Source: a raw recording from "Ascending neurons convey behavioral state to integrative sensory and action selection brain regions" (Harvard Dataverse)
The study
A screen of Drosophila ascending neurons, which project from the ventral nerve cord to the brain. Their axons are imaged in the neck connective while the tethered fly behaves on a ball, spontaneously or after CO2 puffs.

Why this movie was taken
One representative video was made for each of 50 driver lines; different lines label different neurons and are not each other's controls. Here SS36131 split-Gal4 drives OpGCaMP6f (cyan, calcium) and tdTomato (red, activity-independent) in an adult female. Top: side camera, fly facing right, scale unknown. Bottom: synchronized two-photon cross-section, about 0.16 µm/pixel horizontally, vertical scale unknown. White outlines and magenta 0 and 1 are burned-in axon ROI marks, not fluorescence. The excerpt is 300 frames at 30 frames/s (0-9.97 s), seconds 33-43 of a 100 s video, picked automatically from the authors' fluorescence traces. The two-photon image updates only about 4.3 times/s and is noisy, compressed and not dF/F, so small changes may be hidden. Black or warped margins are probably padding or motion correction. No CO2 puff is recorded.

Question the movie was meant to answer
Does calcium fluorescence in the outlined axons vary with what the fly is doing, and if so, with which behaviour?

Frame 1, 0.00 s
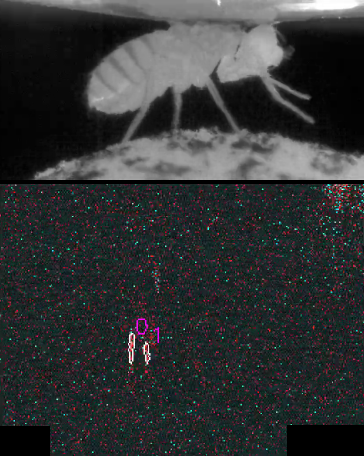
Ascending neurons have their cell bodies in the fly's ventral nerve cord, where they can read leg motor and sensory circuits, and they send axons through the neck to the brain, probably reporting what the body is doing. Here the SS36131 driver labels a sparse set of them; the two outlined axons, 0 and 1, lie side by side in the neck connective and may be a left-right pair. Spikes open voltage-gated calcium channels, calcium binds OpGCaMP6f and its fluorescence rises, then decays over hundreds of milliseconds, so the signal trails and smooths the firing. tdTomato does not respond to calcium, so it marks where the axons are and exposes movement of the tissue. The experiment asks whether calcium in these axons follows a particular action.

At this moment the fly is supporting itself on its middle and hind legs while it holds both forelegs off the ball, stretched forward in front of the head. That posture suits foreleg rubbing or a pause within grooming, but one frame cannot show rhythm, and a static reach is possible. Both axons contain tdTomato with little OpGCaMP6f signal above the noise, so calcium appears low. Raised forelegs alone, then, do not come with obvious activity here, although weak signals could be hidden.

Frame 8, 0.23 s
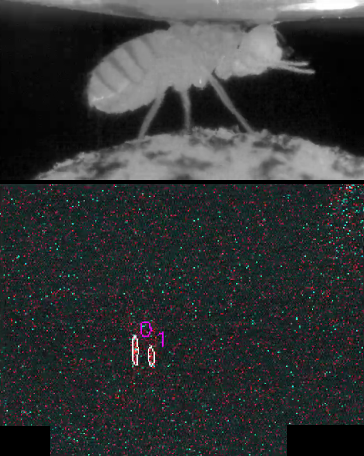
The fly is rubbing its forelegs together, which settles the doubt left by the single earlier frame. The separated tibiae and tarsi close by about 0.1 s, part again at 0.17 s and come back together by 0.20 s, while both legs lift toward head height. Such quick, repeated closing points to a rhythmic motor program in the ventral nerve cord, probably driving the two forelegs in coordination to scrape debris off their bristles. The middle and hind legs serve as props: their feet stay planted and shift slightly forward with the ball, without stepping.

Axons 0 and 1 show no OpGCaMP6f rise above the noise. Only one new two-photon image arrived in this interval, and calcium reports lag firing, so a brief or weak response is not excluded. The outlines and both fluorescence channels shift slightly, so the neck tissue probably moved with the legs, which would not itself indicate a change in firing.

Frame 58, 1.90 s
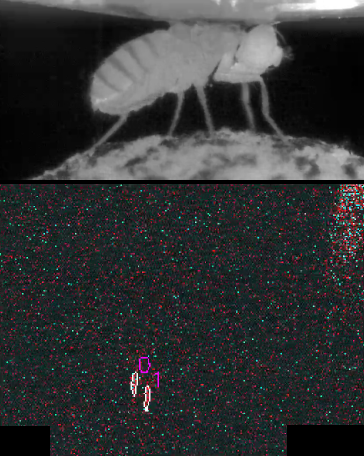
The fly has stopped rubbing its forelegs and is now walking backward. Rubbing lasts until about 0.6 s; the forelegs then come down, and by about 0.7-0.8 s all the legs have joined a stepping rhythm of roughly 0.2 s per cycle. The ball surface turns toward the head, carrying the planted feet with it; forward walking would drive it tailward. Walking comes in two bouts: a fast one peaking at about 1.0-1.2 s, a break at about 1.3-1.5 s in which the ball rolls slightly back and some feet are reset, and a second fast bout from about 1.7 s that is still running at 1.90 s. The ventral nerve cord has therefore probably switched from a foreleg grooming program to a whole-body stepping program with the stroke reversed. In other work, moonwalker descending neurons become active before such head-directed ball rotations (PMC6197219), so a command from the brain is likely here, though not shown.

Axons 0 and 1 keep their tdTomato through seven new scans but show no convincing OpGCaMP6f rise, so any walking-related calcium increase stays below the noise. The axons change position as the forelegs come down, and labelled tissue at the field's edge is brightest in the first fast bout in both markers together, which fits neck movement during walking better than firing.

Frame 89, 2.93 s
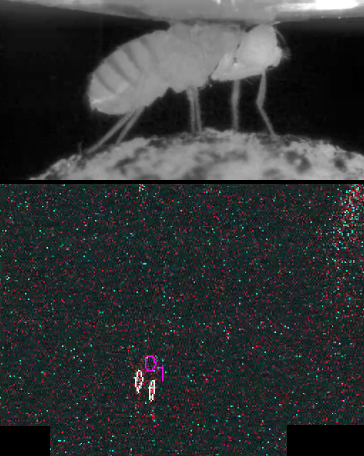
The fly has stopped walking and is standing on all six legs. The ball stops turning toward the head at about 2.0 s, rolls briefly back as a middle leg is repositioned, and is essentially at rest by about 2.25 s, so the stepping rhythm has now been off for about 0.7 s, several cycles. Standing is not motor silence: in insects generally, slow motor neurons and leg proprioceptive reflexes hold the joints against load. One leg shows such a slow process: the lower part of a hind leg creeps backward from 2.3 s on, without a swing, probably as joint torque and load settle after the walk.

Axons 0 and 1 keep their tdTomato and show no OpGCaMP6f rise that stands out in any of four new two-photon scans. Low signal has now accompanied foreleg rubbing, backward walking and rest, so none of these yet stands out as driving the cells. Rest gives a useful baseline, though weak activity could be missed. The outlined axon profiles change between scans even as the body holds still, so their shape is a poor guide to firing.

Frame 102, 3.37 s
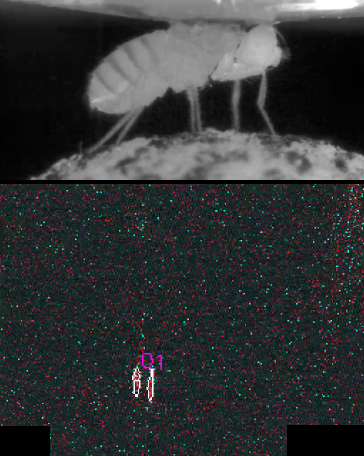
The fly keeps standing on all six legs, so the stepping program stays off, now for about 1.1 s. The forelegs and middle legs hold their places and the ball barely turns, while the lower part of one hind leg goes on creeping slowly backward. Leg motor neurons are probably still supplying postural force, with that leg settling toward a new resting angle.

Two new two-photon scans show tdTomato in both axons, most clearly at 3.13 s, without a matching OpGCaMP6f rise. Calcium left over from the backward walk would probably have largely decayed by now, so this is a fairer resting baseline than before, though weak tonic firing could still lie below the noise.

The axon profiles lengthen and the tissue at the field's edge dims in both markers with almost no leg movement. Walking is therefore not needed for that edge signal to change: the neck tissue may be relaxing slowly after the walk, neck muscles may shift it, or the scans may be warped by motion correction.

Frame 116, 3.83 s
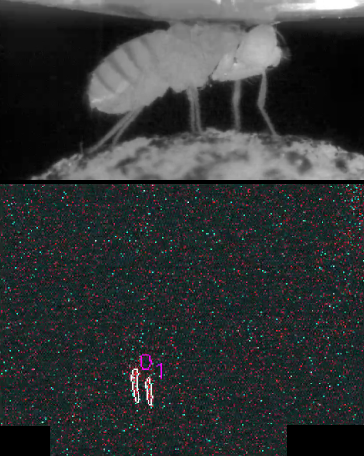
The fly keeps standing, so both grooming and stepping programs stay off, now for about 1.6 s. The forelegs and middle legs hold their places and the ball barely turns. The one exception is a hind leg, whose lower part has been creeping backward since the walk ended: it moves by small continuous amounts rather than in one step at 3.83 s, and no swing follows. This is probably slow postural settling, with tonic motor drive and load moving the joint toward a new equilibrium.

Across two new two-photon scans, axons 0 and 1 keep their tdTomato without a convincing OpGCaMP6f rise. Standing, even with this slow leg movement, therefore brings no calcium increase above the noise in these scans.

Tissue at the field's edge fades further in both markers, and the axon profiles change again, with the body nearly motionless. This supports slow tissue drift or scan correction over leg-driven movement, and gives no reason to infer firing.

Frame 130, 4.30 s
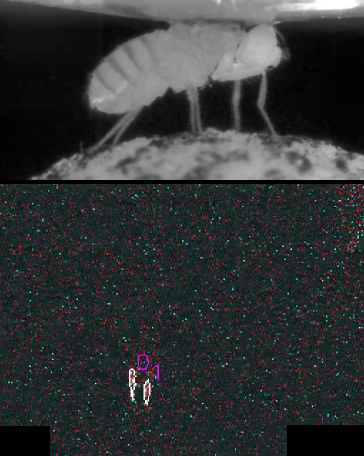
The fly is still standing, with neither stepping nor grooming, and the pause has reached about 2 s. The hind leg continues to creep backward, more slowly than before and without swinging or returning. A movement that slows steadily fits postural settling better than the start of a step.

Axons 0 and 1 keep their tdTomato, and the new two-photon scans show no OpGCaMP6f rise above the noise. The creep has now gone on for about two seconds, long enough for a lagging calcium signal to have appeared, so it probably does not drive the cells strongly.

Tissue at the field's edge brightens slightly in both markers while the body is nearly motionless. It therefore does not simply drift steadily away but moves in and out of the imaged plane; small neck movements could do this, as could scan correction. A change shared with calcium-insensitive tdTomato is not evidence of firing.

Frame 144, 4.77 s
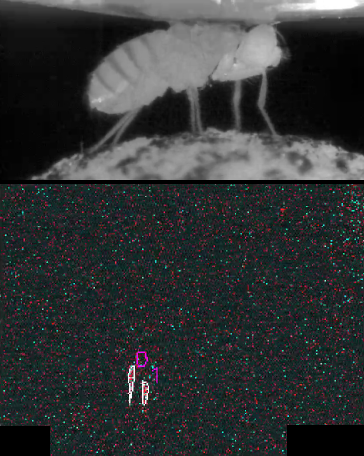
The fly is still standing, with the grooming and stepping programs off, and the pause now spans about 2.5 s. The hind leg has completed most of its slow backward creep and continues only slightly, as expected if postural drive and load are approaching a balance.

Axons 0 and 1 keep their tdTomato in two new two-photon scans, with no OpGCaMP6f rise that stands out in either. A few OpGCaMP6f-channel pixels beside axon 1 lie outside its outline and look like scattered noise. Averaged over all the standing scans so far, however, OpGCaMP6f in both axons is slightly higher than during rubbing and backward walking, with tdTomato unchanged. This could mean somewhat more activity at rest, or suppression during leg movement, but the difference is close to the noise and coincides with a change in axon position.

Tissue at the field's edge now shows little of either marker, with scattered OpGCaMP6f-channel pixels. With the signal this sparse, noise or a different piece of tissue entering the plane is likelier than a calcium response.

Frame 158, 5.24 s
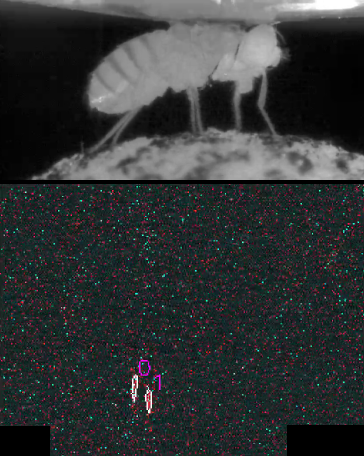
The fly, still standing, has begun a new action: it is probably extending its proboscis. A blunt process emerges under the head between the forelegs at 5.20 s and is clearly longer by 5.24 s, while all the feet and the ball hold still. The planted feet argue against a foreleg step, though a shift of the upper foreleg segments is possible. In flies generally, motor neurons in the brain's subesophageal zone drive proboscis muscles to swing the mouthparts down and out, so this movement can start without the leg circuits of the nerve cord. Nothing here shows what triggered it.

Axons 0 and 1 contain tdTomato without a convincing OpGCaMP6f rise, but the newest two-photon scan appeared by 5.07 s, before the extension was visible. It therefore shows a quiet state just beforehand and cannot yet test a response. The axons also shifted position in that scan, so tissue motion preceded the visible protrusion.

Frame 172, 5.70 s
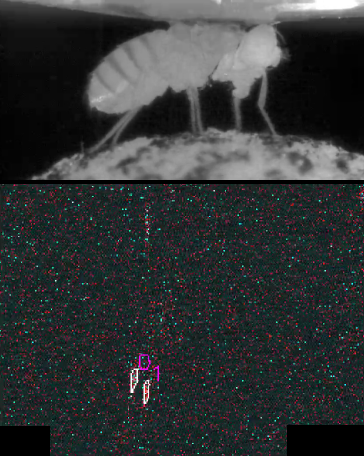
The fly extends its proboscis fully, holds it, and is just starting to pull it back, which strengthens the proboscis-extension reading. The process under the head reaches full length by 5.41 s, stays there with a blunt tip until about 5.64 s, and is shorter by 5.70 s, while the forelegs and middle legs hold still, so a foreleg shift is now unlikely. A hold of about a quarter second suggests sustained drive from proboscis motor neurons, which lie in the brain's subesophageal zone (PMC5315463), without obvious recruitment of the leg circuits. No food or other trigger is visible.

Two new two-photon scans, the first since the extension became visible, show tdTomato in axons 0 and 1 but no convincing OpGCaMP6f rise. The cells therefore show no strong early response, though a slowly building signal could still emerge.

Tissue at the field's edge stays almost absent in both markers, while a small labelled patch with both markers appears away from the outlined axons at 5.54 s. The cleft between head and thorax also opens slightly, so the extension may shift the neck tissue through the imaged plane.

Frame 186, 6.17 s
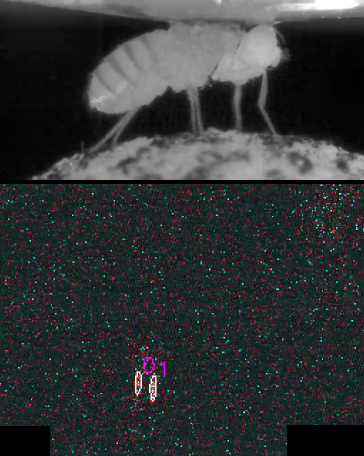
The fly is pulling its proboscis back in, ending the extension. The process under the head shortens from 5.67 s, has lost most of its length by about 5.95 s, and then settles slowly, with a small bulge still under the head at 6.17 s. The main withdrawal takes about 0.3 s, probably because retractor muscles take over as extensor drive ends in the brain's subesophageal zone. The fly otherwise stands quietly, and its hind-leg creep is nearly over.

Axons 0 and 1 show clear tdTomato from 6.00 s. Axon 1 also shows more OpGCaMP6f in that scan than in any earlier one, about 0.8 s after the extension began. It is a single scan and tdTomato is near the top of its range too, so better placement in the plane or noise could explain it; a weak delayed response cannot be excluded, but a strong one is unlikely.

Both markers return at the field's edge during the retraction and the axons shift again, which fits proboscis and head movement displacing the neck tissue.

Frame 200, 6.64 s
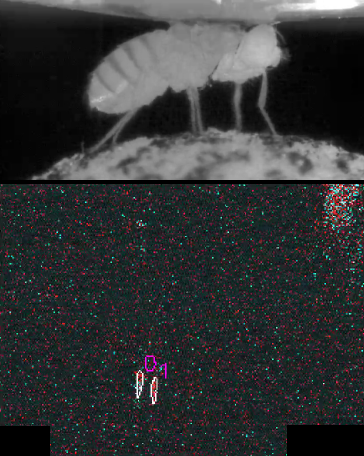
The fly has settled back into quiet standing: no second extension has followed, and its proboscis is in apart from a small bulge that keeps subsiding. Its legs have been without stepping for more than 4 s and the hind-leg creep has stopped, so steady postural drive and load now probably balance.

Axons 0 and 1 keep their tdTomato in two new two-photon scans. A few OpGCaMP6f-channel pixels lie in the lower part of axon 0 from 6.47 s, but they are too few, and confined to one scan, to separate from noise. Axon 1 has returned to its usual level, so no sustained delayed response to the proboscis movement is evident.

Tissue at the field's edge brightens strongly in both markers from 6.24 to 6.47 s, and the axons shift slightly. The shared rise points to labelled tissue entering the imaged plane. It comes after the main retraction, as the mouthparts finish closing, so it could reflect the neck tissue sliding back, or scan correction, rather than firing.

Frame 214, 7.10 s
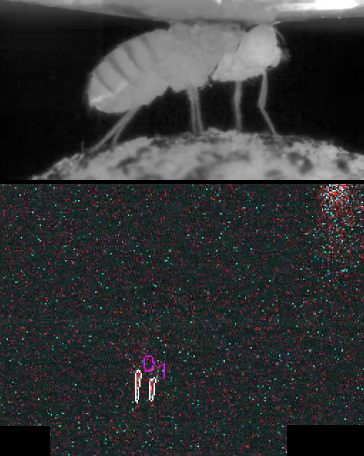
The fly keeps standing quietly, with no stepping, grooming or second proboscis extension; its legs have been without stepping for about 4.8 s. Its leg motor system is probably still supplying only steady postural drive. More than a second has passed since the retraction, so if extensions recur they are not part of a rapid pumping rhythm.

Axons 0 and 1 keep their tdTomato in two new two-photon scans without a convincing OpGCaMP6f rise. The few OpGCaMP6f-channel pixels seen in axon 0 at 6.64 s have not grown into a sustained signal by 7.10 s, which supports noise over a delayed response to the proboscis movement.

Labelled tissue at the field's edge shows relatively more OpGCaMP6f-channel signal at 6.87-6.90 s, then returns to stronger tdTomato at 6.94 s. A brief calcium change there is possible, but the tissue's outline changes too and the shift lasts a single scan, so different tissue passing through the plane is likelier. It says nothing about firing in axons 0 and 1.

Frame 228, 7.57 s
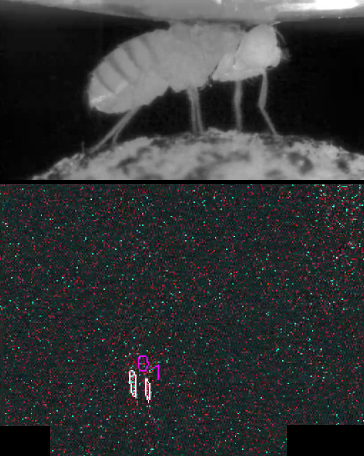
The fly keeps standing quietly, with its feet in place and its proboscis retracted. The leg pause now spans about 5.3 s, and at least 1.6 s have passed without a second extension. The stepping, grooming and proboscis programs therefore all appear off, leaving probably only steady postural drive to the legs.

Axons 0 and 1 show no OpGCaMP6f rise above the noise in two new two-photon scans. Axon 1 keeps its tdTomato, but axon 0 holds less of it by 7.40 s, as its outline changes. Because tdTomato does not report calcium, axon 0 has probably moved partly out of the imaged plane, so its OpGCaMP6f signal is now weaker evidence of silence.

Tissue at the field's edge fades in both markers over the same two scans. The coincidence with the change in axon 0 suggests that the neck tissue moved as a whole, or that scan correction changed, without visible limb movement.

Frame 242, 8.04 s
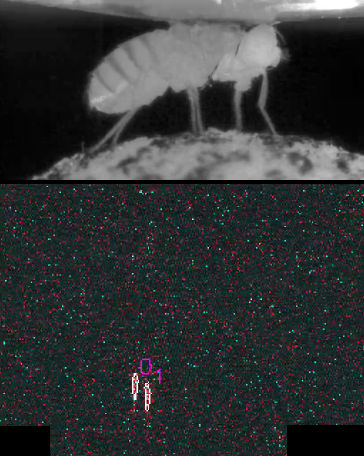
The fly is extending its proboscis a second time. A blunt process appears under the head by 8.00 s and is still out at 8.04 s, while all the feet and the ball hold still. Motor neurons in the brain have therefore probably driven the mouthparts again without obviously recruiting the leg circuits. The two extensions begin about 2.8 s apart, too slow and too few to call pumping. No trigger is visible.

Axon 0 regains tdTomato by 7.80 s, so it has returned to the imaged plane, and neither axon shows a convincing OpGCaMP6f rise. The newest scan appeared at 7.87 s, before the process was visible, so it cannot test a response.

In that scan the axons shift slightly and the tissue at the field's edge disappears in both markers. A shift also preceded the first extension, so internal neck movement may come before the visible protrusion, but shifts during rest make this uncertain.

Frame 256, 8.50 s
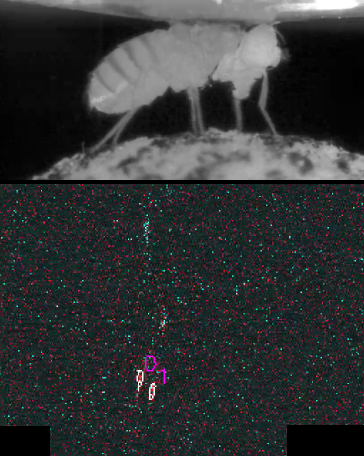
The fly pushes its proboscis farther out, holds it briefly and begins to withdraw it, so the second extension resembles the first. The process under the head reaches full length at about 8.34-8.44 s and is already shorter at 8.50 s, while the feet and ball stay still. This again suggests a short burst of drive from proboscis motor neurons in the brain, without obvious recruitment of the leg circuits.

Axons 0 and 1 keep clear tdTomato in two new two-photon scans, the first to sample this extension, without an OpGCaMP6f rise. The later scan, from 8.34 s, comes only about a third of a second after the extension was first seen, so a slow response remains possible.

In that scan both axon profiles shorten, while small patches, mostly OpGCaMP6f with some tdTomato, appear outside the outlines. A patch in a similar place came into the plane during the first extension and once during standing, then with more tdTomato than OpGCaMP6f. The movement probably brings other neurites into the plane again; their relatively higher OpGCaMP6f this time could be calcium activity or a different part of the tissue.

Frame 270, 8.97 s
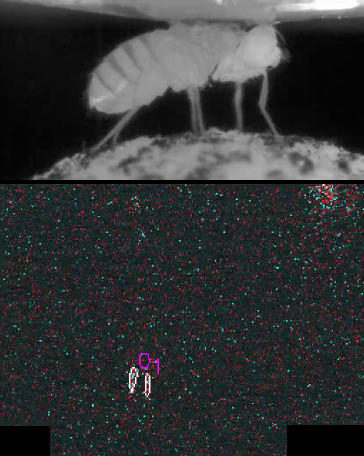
The fly has retracted its proboscis, ending the second extension. The process under the head shortens from about 8.48 s and is almost gone by 8.74 s, leaving a small bulge that subsides through 8.97 s, while the feet and ball hold still. Both extensions lasted nearly 0.8 s from first appearance to near-complete withdrawal, each with a retraction of about 0.3 s, so the brain's proboscis motor circuit probably ran a similar, brief extend-hold-retract sequence twice, leaving the standing legs undisturbed.

Axons 0 and 1 keep their tdTomato, fainter in axon 0 at 8.74 s, with no convincing OpGCaMP6f rise in two new scans. The later one, from 8.80 s, comes about 0.8 s after the extension was first seen, so a second extension has also passed without a strong response so far.

The patches outside the outlines largely fade at 8.74 s as both axons shift, and tissue with both markers returns at the field's edge by 8.80 s, much as around the first retraction. This supports proboscis movement displacing neck tissue, without excluding brief calcium activity in those patches.

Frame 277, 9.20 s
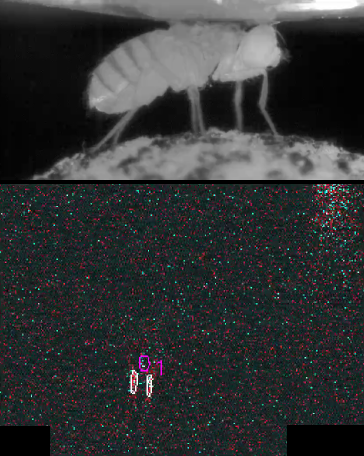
The fly has returned to quiet standing, with its proboscis in and its feet in place, as it did after the first extension. Its stepping and grooming programs have stayed off for about 7 s, so the legs are probably still receiving only steady postural drive.

The one new two-photon scan, from 9.04 s, comes about 1.1 s after the second extension began. Axon 1 shows more OpGCaMP6f in it than in any earlier scan, with clear tdTomato; axon 0 does not stand out. The previous highest value for axon 1 came at 6.0 s, about 0.8 s after the first extension began. The repetition suggests a weak, delayed response related to proboscis extension or retraction, but two single scans are also compatible with noise or placement in the plane. No strong or lasting response is present.

Labelled tissue at the field's edge extends farther into the plane in both markers, in about the same proportion as at 8.97 s. This favours tissue settling into the plane after the retraction over a calcium change there.

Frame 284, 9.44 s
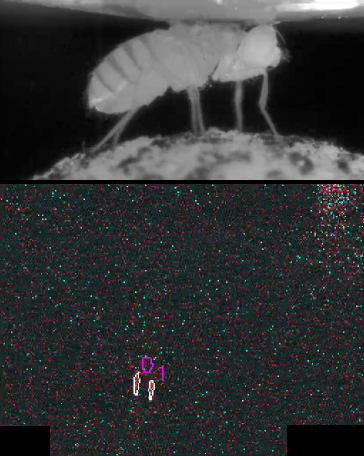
The fly keeps standing quietly, with its feet and the ball in place and its proboscis in. The leg pause now spans about 7.2 s. At least 0.7 s have passed since the second retraction without another extension, about as long as either extension lasted, so the proboscis motor circuit is not cycling rapidly.

Axons 0 and 1 keep clear tdTomato in the one new two-photon scan, from 9.27 s, with almost no OpGCaMP6f signal inside the outlines. The OpGCaMP6f pixels seen in and beside the axons at 9.20 s, mainly axon 1, are gone in this scan. Whatever raised them lasted a single scan: noise remains the simplest reading, although a weak, brief calcium signal cannot be excluded. With tdTomato showing that both axons remain in the plane, their low OpGCaMP6f signal is reasonable evidence that they are not strongly active at rest.

Both axons shift slightly together, and labelled tissue at the field's edge stays in the plane in both markers, so small neck-tissue movement continues without visible behaviour.

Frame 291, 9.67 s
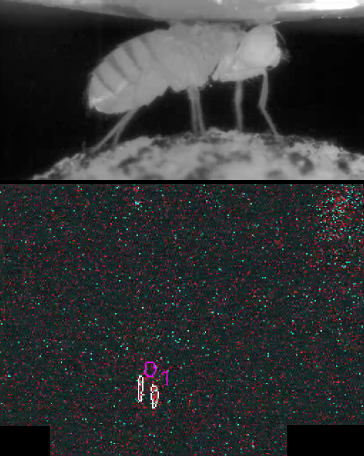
The fly keeps standing quietly, with its proboscis in and its feet and the ball in place. The leg pause now spans about 7.4 s, and at least 0.9 s have passed since the second retraction. The stepping, grooming and proboscis programs all appear off, probably leaving only steady postural drive.

Axon 1 keeps clear tdTomato without a convincing OpGCaMP6f rise in the one new two-photon scan, from 9.50 s, so it is probably still quiet. Axon 0 holds less tdTomato than at 9.44 s as both axons shift and their profiles change, so it has probably slipped partly out of the plane again and its low signal says less about firing.

Labelled tissue at the field's edge thins in both markers in the same scan, which again fits neck-tissue movement or scan correction. So far no action has come with a clear calcium rise in either axon; they may respond to something not performed here, or too weakly to see.

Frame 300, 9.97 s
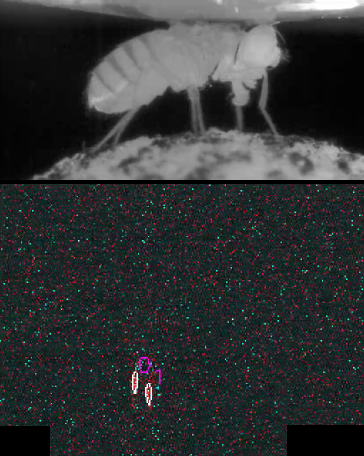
The fly is extending its proboscis a third time, so the mouthparts motor program in the brain has switched on again while the leg circuits hold their stance. A blunt process emerges under the head by 9.74 s and is still lengthening slightly at 9.97 s, with a broad tip, while the feet and ball stay still. This onset comes about 1.7 s after the second, against 2.8 s before, which hints at a bout, though three events do not establish acceleration.

Axons 0 and 1 keep clear tdTomato in two new two-photon scans without a convincing OpGCaMP6f rise. The last scan comes only about 0.25 s after onset, so a response to this extension remains untested. Neither axon shows a stepwise buildup of signal over the three extensions.

Labelled tissue at the field's edge vanishes in both markers by 9.74 s, and the axon profiles shorten by 9.97 s, much as around the second extension. The edge tissue has now been absent during the rising phase of all three extensions and returned with both retractions, which strengthens the link between proboscis movement and neck-tissue displacement.

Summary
Ascending neurons carry information from the ventral nerve cord to the brain; spiking should raise OpGCaMP6f fluorescence in their neck axons, while tdTomato marks the axons regardless of activity. The fly rubbed its raised forelegs until about 0.6 s, probably under a rhythmic nerve-cord program, then walked backward in two bouts, peaking at about 1.0-1.2 s and again from 1.7 s to about 2.0 s. From about 2.25 s it stood, while one hind leg crept slowly backward until about 6 s. During standing it extended its proboscis at about 5.2 and 8.0 s, each time for nearly 0.8 s, and a third time from 9.7 s, still out at the end. Brain motor neurons probably drove these movements, without stepping commands to the legs. Axons 0 and 1 moved through the neck field but showed no strong, lasting OpGCaMP6f rise during any action.

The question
This movie answers only partly. No calcium change is clear enough by eye to assign to a behaviour. In the SS29621 movie, the same measurement picked up a large OpGCaMP6f rise shared by both axons, so a change of that size would have been seen here. Two weak trends remain. Averaged over ten scans, OpGCaMP6f in both axons was roughly 10% lower during rubbing and walking (0-2.0 s) than afterward, with tdTomato unchanged; this may mean less activity during leg movement, but it rests on a single transition that coincided with a change in axon position and noisy video. Axon 1 also had its two highest values in single scans at 6.0 and 9.0 s, about 0.8 and 1.1 s after the first two extensions began; noise is not excluded. The third extension was cut short. Neither silence nor independence from behaviour is proven, and no sustained forward walking appeared.

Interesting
1. Neck tissue moved with the body. The axons changed position as the forelegs came down at about 0.4-0.6 s, moved farther during the first fast walking bout, and returned partly at 1.57 s and 8.58 s. Labelled edge tissue was nearly absent during the rising phase of all three extensions and returned with both retractions. Head and mouthpart posture may set neck-tissue position; the nerve cord is known to move and deform during behaviour (PMC6197219). Moderately sure, since scan correction could contribute; correlate tracked head pitch with raw tdTomato displacement.

2. The proboscis extended three times without food in view, with onsets 2.8 s and then 1.7 s apart, all during standing. This could be a spontaneous bout that is favoured when leg programs are off. Sure of the events, unsure of the pattern; score the full 100 s video and other flies, and vary hunger or thirst.

3. An unoutlined patch came into the plane several times, at rest and during the first two extensions, usually with more tdTomato than OpGCaMP6f. Only at 8.34 s did OpGCaMP6f exceed tdTomato. It could be another active neurite, or a different part of the tissue. Low confidence; image volumes with tdTomato ratios, and repeat with calcium-insensitive GFP.

